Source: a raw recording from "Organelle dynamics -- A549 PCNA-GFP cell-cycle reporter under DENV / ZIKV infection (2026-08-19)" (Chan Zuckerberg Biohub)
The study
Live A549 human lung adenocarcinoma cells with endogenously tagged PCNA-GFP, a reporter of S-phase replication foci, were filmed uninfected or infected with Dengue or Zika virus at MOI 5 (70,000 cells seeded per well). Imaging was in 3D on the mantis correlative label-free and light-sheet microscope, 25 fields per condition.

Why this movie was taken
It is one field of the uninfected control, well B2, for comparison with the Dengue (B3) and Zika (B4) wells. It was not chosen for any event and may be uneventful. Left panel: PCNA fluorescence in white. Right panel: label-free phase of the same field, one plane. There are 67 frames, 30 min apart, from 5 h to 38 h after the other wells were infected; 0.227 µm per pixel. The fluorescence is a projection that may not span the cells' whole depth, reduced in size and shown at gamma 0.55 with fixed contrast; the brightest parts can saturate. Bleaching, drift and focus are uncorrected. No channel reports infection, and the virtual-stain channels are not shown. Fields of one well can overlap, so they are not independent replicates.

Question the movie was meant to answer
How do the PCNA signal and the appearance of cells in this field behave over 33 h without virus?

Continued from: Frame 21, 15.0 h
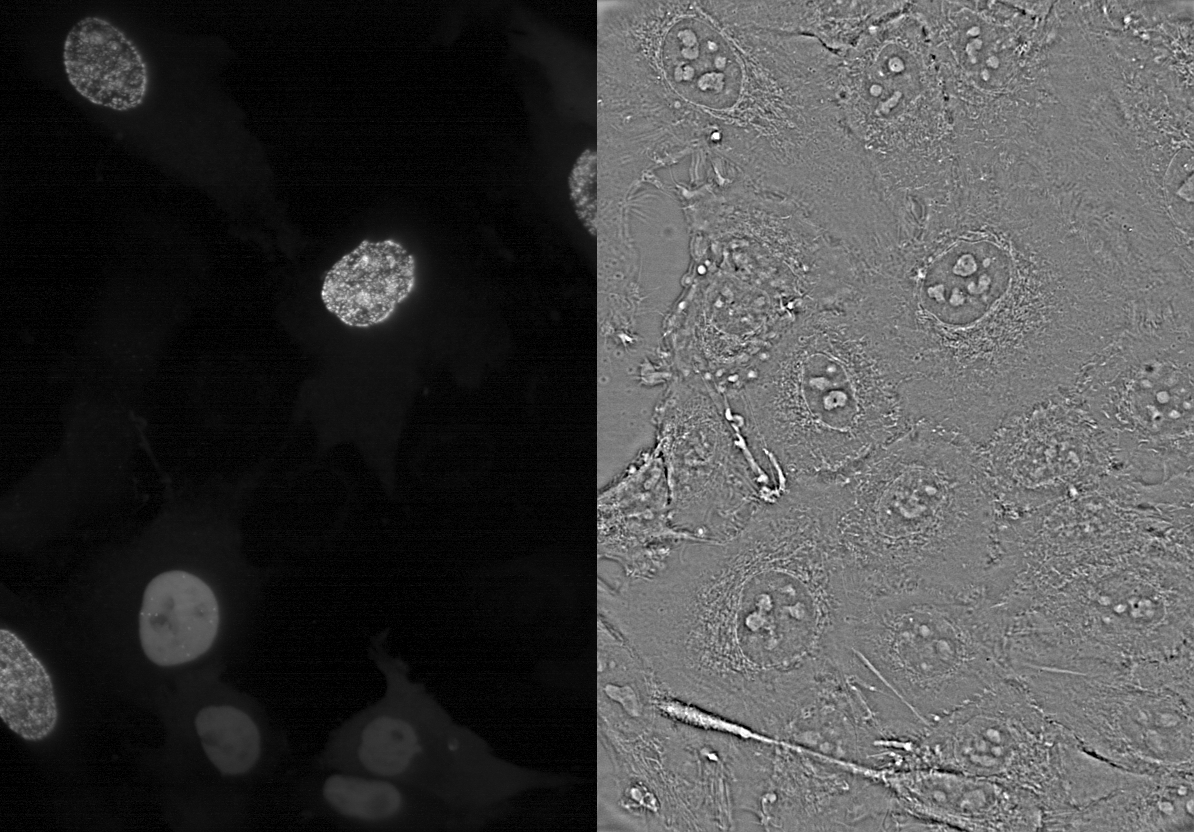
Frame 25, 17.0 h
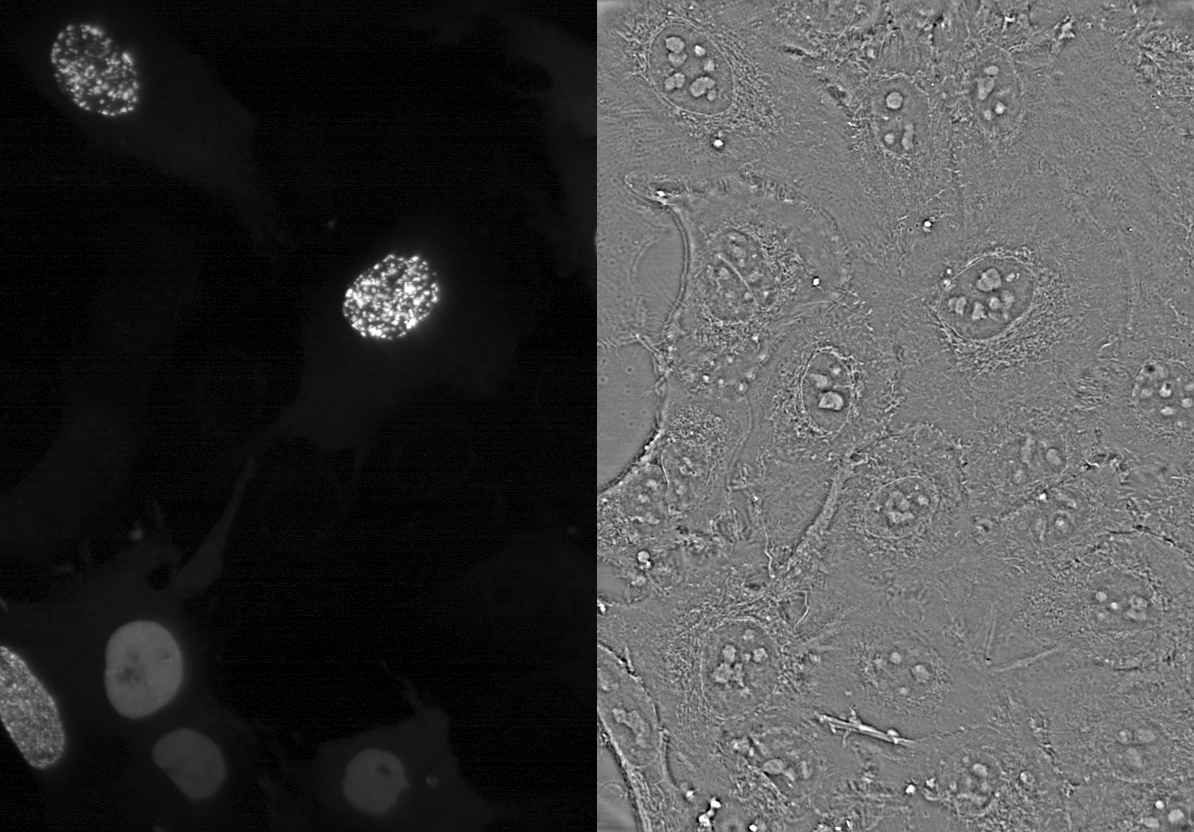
Both upper cells move from mid into late S phase, having replicated for at least 12 h. In the central cell the dense mid-S foci thicken from 16.0 h, and by 17.0 h they are large, very bright clusters with dark nucleoplasm between them. The upper-left cell makes the same change slightly later, clearest at 16.5 to 17.0 h. This repeats the pattern of the two cells that finished earlier: replication is probably concentrating in late-firing heterochromatin. The former bottom-central cell, now at the left edge, still has fine foci and a marked rim, so it lags, probably in mid S.

The lower-left neighbour has not divided 7.5 h after its bulk foci dispersed, about twice the other cell's G2. Its few points are sparser by 17.0 h, so slow repair or a checkpoint delay is plausible. It migrates away, drawing out a long process, probably a trailing tail still anchored near the central cell.

The right-edge nucleus and one diffuse bottom nucleus move out of view, the latter's cell retracting its long tail, so neither can be staged further.

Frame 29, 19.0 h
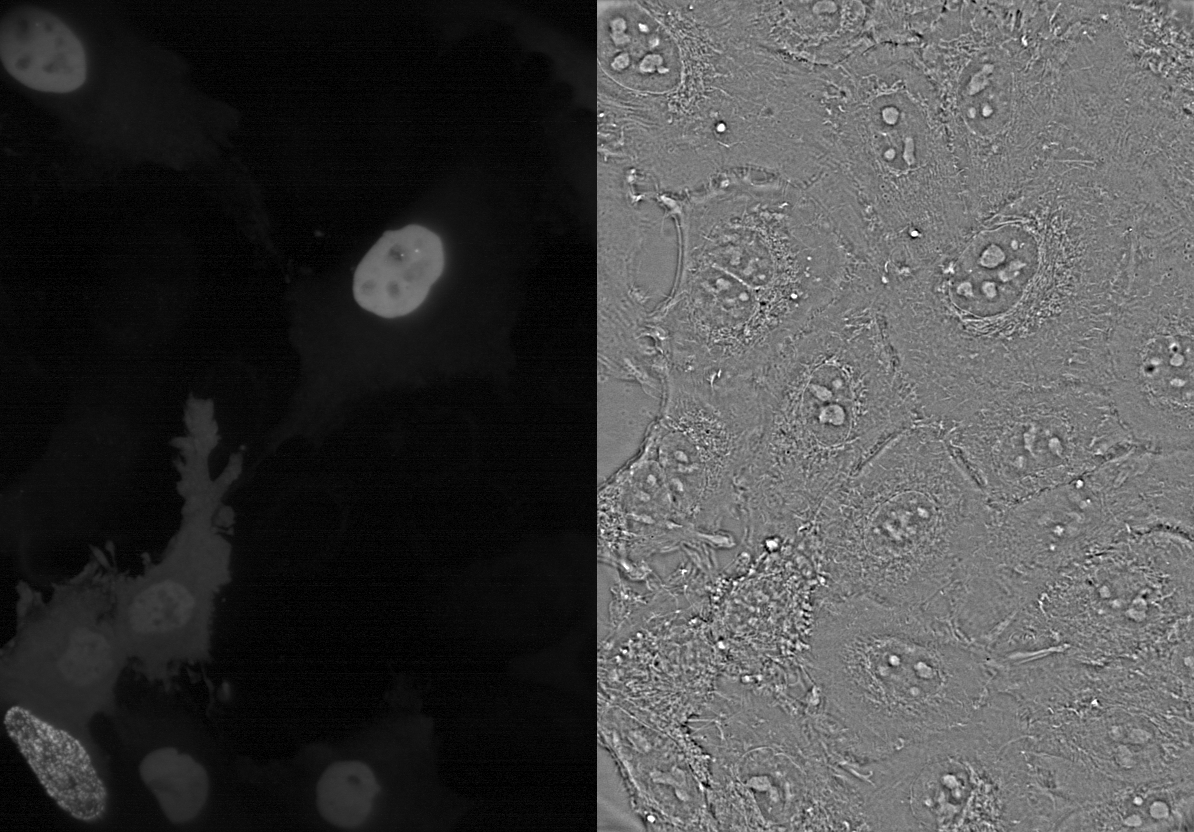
The lower-left neighbour finally leaves G2 and divides, so its persistent PCNA points marked a delay, not an arrest. Its nucleus is intact at 17.5 h while the cell body is already retracting. By 18.0 h PCNA fills a round cell, implying envelope breakdown, and a faint darker band across it may be the chromosome plate. Two blebbing daughters follow at 18.5 h, and by 19.0 h PCNA is re-entering both nuclei. G2 thus lasted about 8 h, roughly twice that of the first cell. One daughter respreads on the side where the mother's processes lay. Its main lobe runs beside the line of the long process rather than along it, and only a smaller branch points toward the central cell, so guidance by the mother's fibres is at most partial.

Both upper cells finish bulk replication. The upper-left loses most foci by 17.5 h and is nearly uniform by 18.0 h; the central cell keeps large clusters at 17.5 h, but is nearly uniform at 18.0 h, with only a few points later. Clamp release is therefore fast after an S phase of at least 12 h. The left-edge cell still carries replication foci 13.5 h after entering S.

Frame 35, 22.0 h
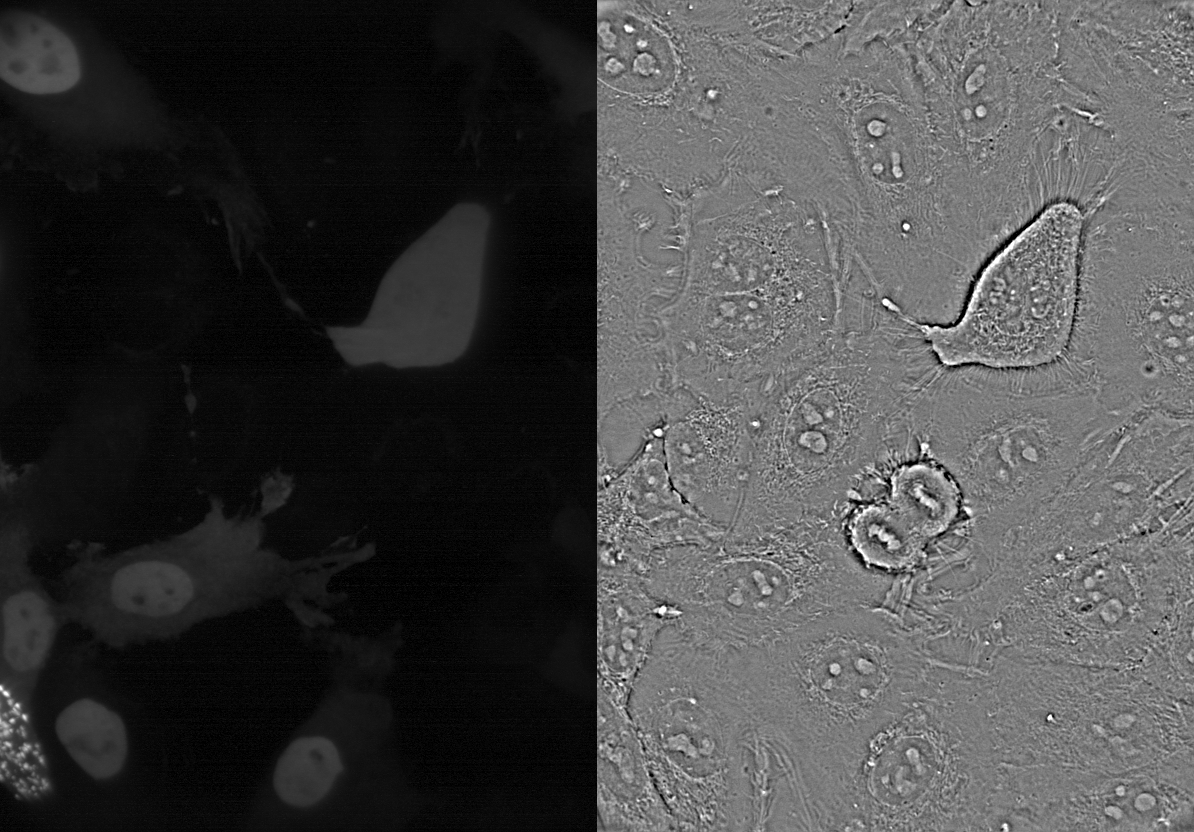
The central upper cell goes from G2 into mitosis. PCNA stays concentrated in an intact nucleus through 21.5 h, but by 22.0 h it fills a contracted cell hung on retraction fibres, with no nuclear boundary, implying envelope breakdown. Bulk foci dispersed by 18.0 h, so G2 lasted about 4 h, close to the first cell's and half the lower-left neighbour's. The upper-left cell, nearly uniform since about 18.0 h, has not rounded.

An unlabelled cell below it divides faster than the sampling: it has rounded and lost distinct nucleoli at 21.5 h, and by 22.0 h a furrow separates two lobes, each with a bar that is probably segregated chromosomes.

The lower-left neighbour's visible daughter gains nuclear PCNA while many small nucleolar gaps become two, probably as nucleoli fuse in early G1. It withdraws the lobe it extended just after division, leaving a beaded strand. Its smaller branch meets the central cell's tail by 20.5 to 21.5 h, then gives way to a new sideways protrusion.

The left-edge cell reaches late S, its fine foci now large, separate clusters, over 16 h after S entry.

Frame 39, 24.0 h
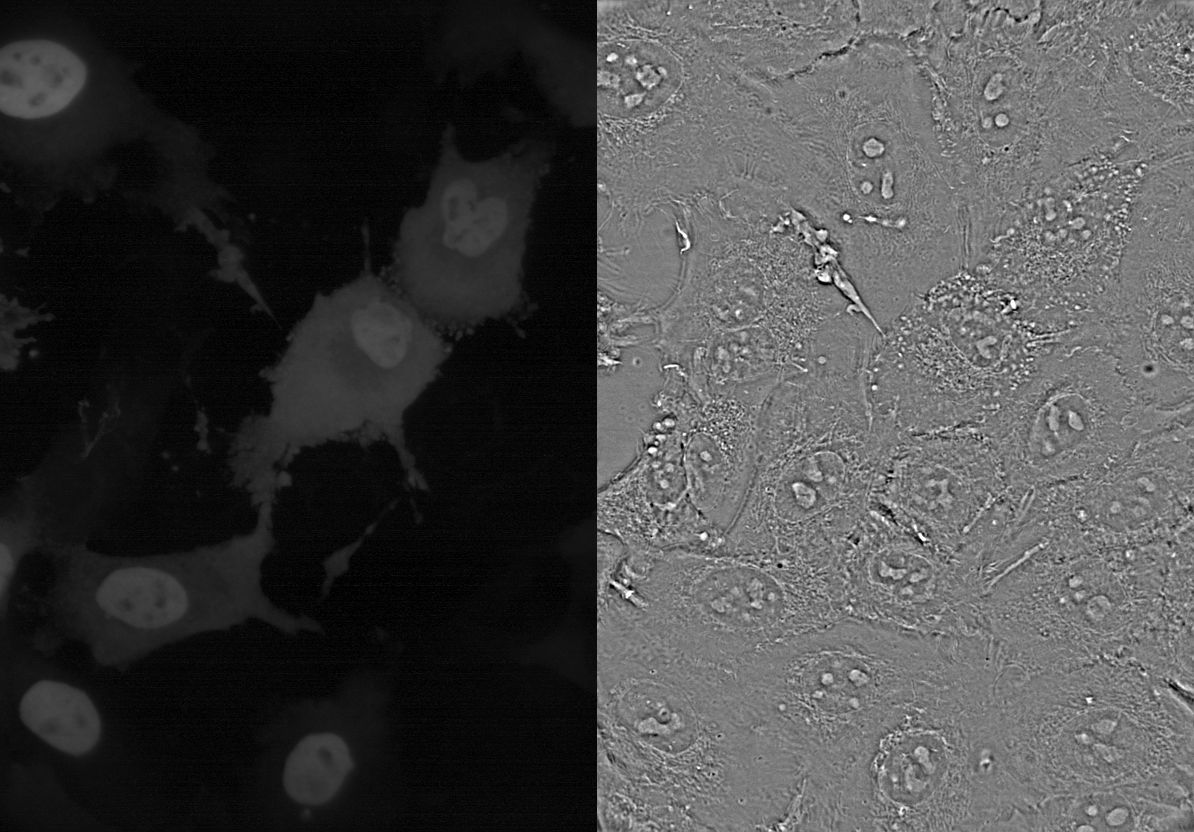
The central upper cell completes mitosis and its daughters re-enter interphase. A furrow pinches the round body at 22.5 h, and by 23.0 h two respreading daughters already show faint nuclear PCNA. Both nuclei become distinct by 24.0 h, but neither forms foci, so this fits nuclear re-import in early G1. Dispersed PCNA thus lasted about 1 h, as in the first cell. Their lobed nuclear outlines may reflect incomplete rounding after envelope reassembly.

The left-edge cell finishes bulk replication: its clusters thin out as the nucleoplasm brightens at 22.5 h, and the visible nucleus is nearly uniform at 23.0 h before leaving view. Its S phase lasted about 17 h, unusually long for an uninfected cell. The upper-left cell remains in G2 some 6.5 h after losing most foci.

The unlabelled daughters respread by 22.5 h and rebuild clear nucleoli by 24.0 h. The lower-left daughter extends a process toward a newborn cell; a PCNA-containing strip nearby is either pinched-off cytoplasm or joined by an unseen tether.

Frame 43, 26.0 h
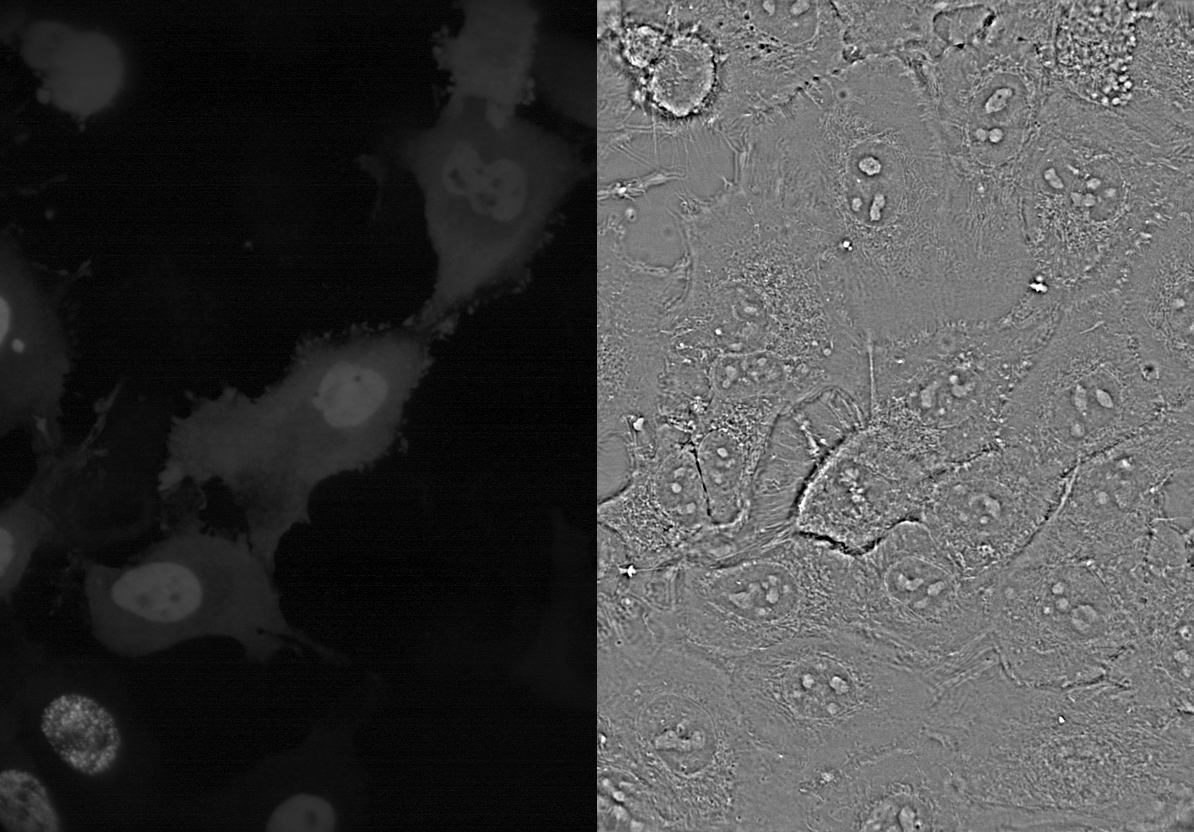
The left daughter of the lower-central cell enters S phase. Its nucleus, in view since the division about 12.0 h, is diffuse through 25.0 h, finely speckled at 25.5 h and full of bright foci by 26.0 h, probably as clamps load at many early origins. Its G1 thus lasted about 13.5 h. Its sister is still diffuse, so the two are no longer in step. A nucleus arriving below already carries foci.

Two labelled cells are in mitosis. The upper-left cell keeps PCNA in an intact nucleus through 25.0 h, but by 25.5 h dimmer PCNA fills a spherical cell with a darker band, probably the chromosome plate. G2 thus lasted about 7 to 8 h, close to the lower-left neighbour's. By 26.0 h a smaller lobe adjoins the sphere: cytokinesis or a large bleb. At the top edge near the upper central daughter, another cell is round at 25.0 h and blebbing from 25.5 h with PCNA throughout, probably a newborn daughter.

The lower of the central cell's daughters regains a rounder nucleus; its sister's stays lobed. A left-edge cell carries a small PCNA-rich body beside its nucleus, possibly a micronucleus. An unlabelled central cell contracts at 26.0 h with its nucleoli breaking up, probably entering mitosis.

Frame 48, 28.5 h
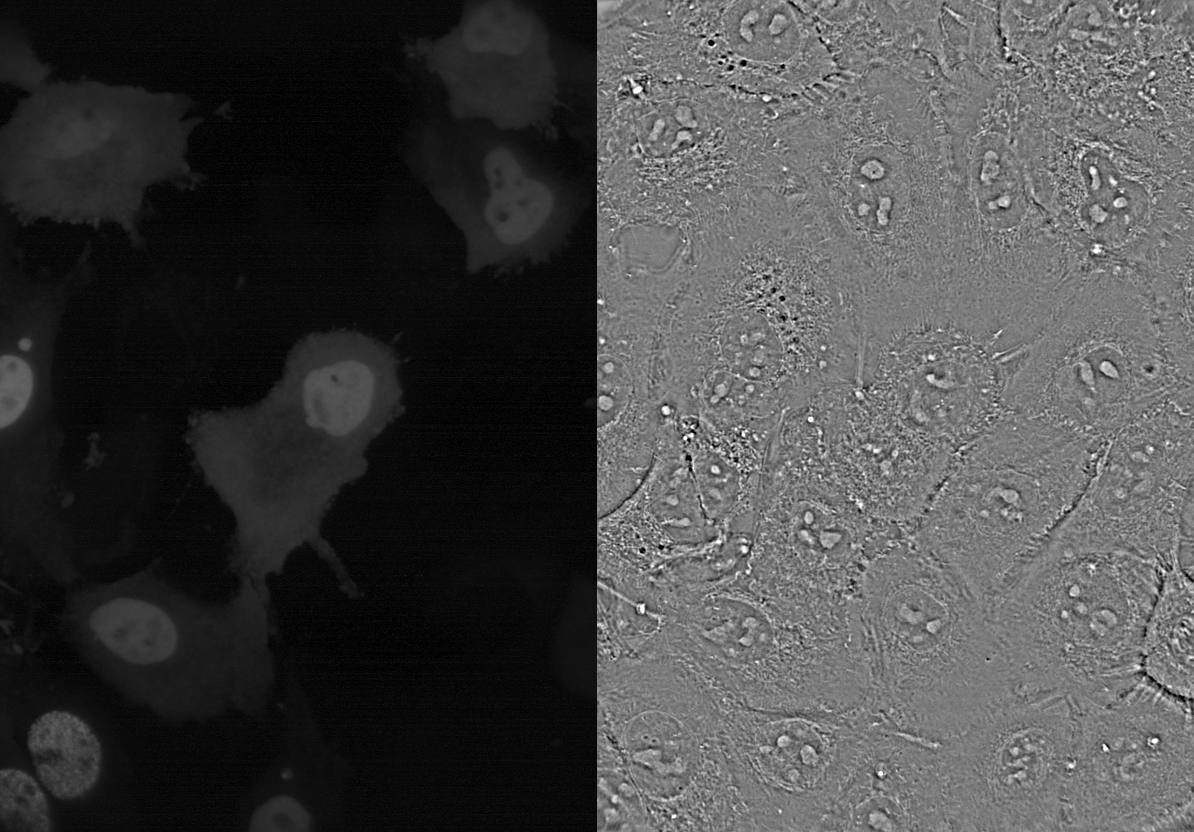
The upper-left cell completes division: by 26.5 h its sphere gives way to a spreading, blebbing daughter, so the adjoining lobe was probably the second daughter, now beyond the edge. Nucleoli reappear by 27.0 h, when nuclear PCNA is already about 1.4 times the cytoplasmic signal, rising to about 1.9 times by 28.5 h. PCNA therefore begins to return within about an hour, then accumulates gradually, trailing the central cell's daughters by roughly an hour. The blebbing cell at the top right also rebuilds a nucleus, faint at 26.5 h and clear by 27.5 h, supporting a recent division.

The contracted unlabelled cell divides by 26.5 h, confirming mitosis. Its daughters match PCNA-free gaps in the overlying or adjoining labelled cells, which yield as they respread. Another unlabelled cell, at the lower right, rounds at 26.5 h and has split by 27.0 h; one at the right edge is rounding at 28.5 h, probably to divide.

The central cell's daughters lose contact after 27.0 h and gain nuclear PCNA without foci, consistent with G1; the upper nucleus becomes more compact. The bottom-left nucleus keeps dense, fine foci, still early S, while its sister stays diffuse at 28.5 h. The left-edge PCNA body persists, supporting a micronucleus.

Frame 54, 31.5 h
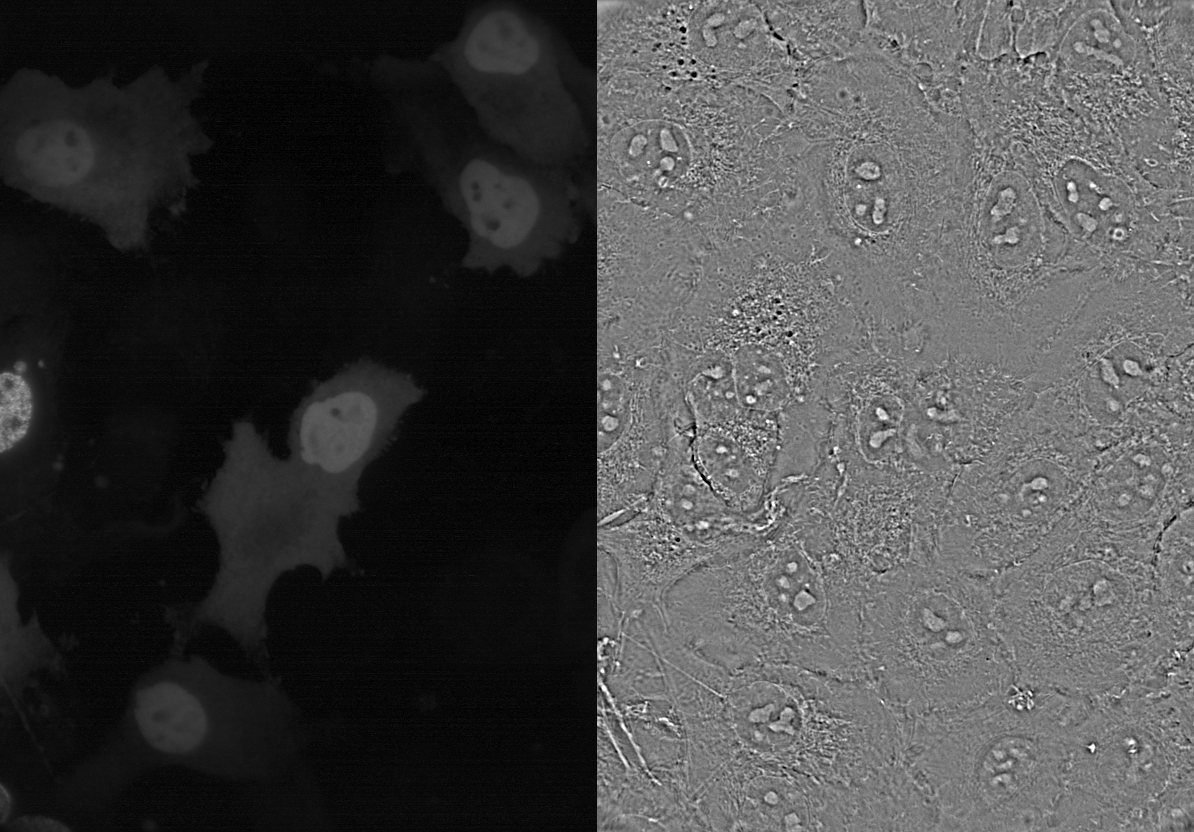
The left-edge nucleus enters S phase. PCNA is diffuse there at 29.0 h, shows faint points at 29.5 h, forms clear foci by 30.0 h and fills the nucleus with bright, separate foci by 31.5 h, so it was in late G1. The signal is probably soluble clamp loading at newly fired origins. Its coarseness so soon after entry does not by itself mean late S. The small round body beside it is still smooth at 31.0 h but speckled with PCNA at 31.5 h, about 1.5 to 2 h behind. Foci forming inside it suggest DNA replicating in its own envelope, so it is probably a micronucleus. In other cells many micronuclei replicate poorly, though some keep pace with the nucleus (PMC6051344). A smaller bright speck further out is separate and may be a fragment.

The upper-left daughter's nucleus stands out with dark nucleoli by 31.0 to 31.5 h, with PCNA about three times the cytoplasmic level. Most of this late rise comes from a dimming cytoplasm, as expected if the cell spreads thinner, and the central cell's daughters took about as long to reach that contrast.

The central labelled cell thins its tail, still touching its lower neighbour at 31.0 h, and largely withdraws it by 31.5 h. Both nuclei stay diffuse. The bottom-left nuclei keep replication foci through 30.0 h, then move out of view. The rounded right-edge cell is lost by 29.0 h, so its division is unconfirmed.

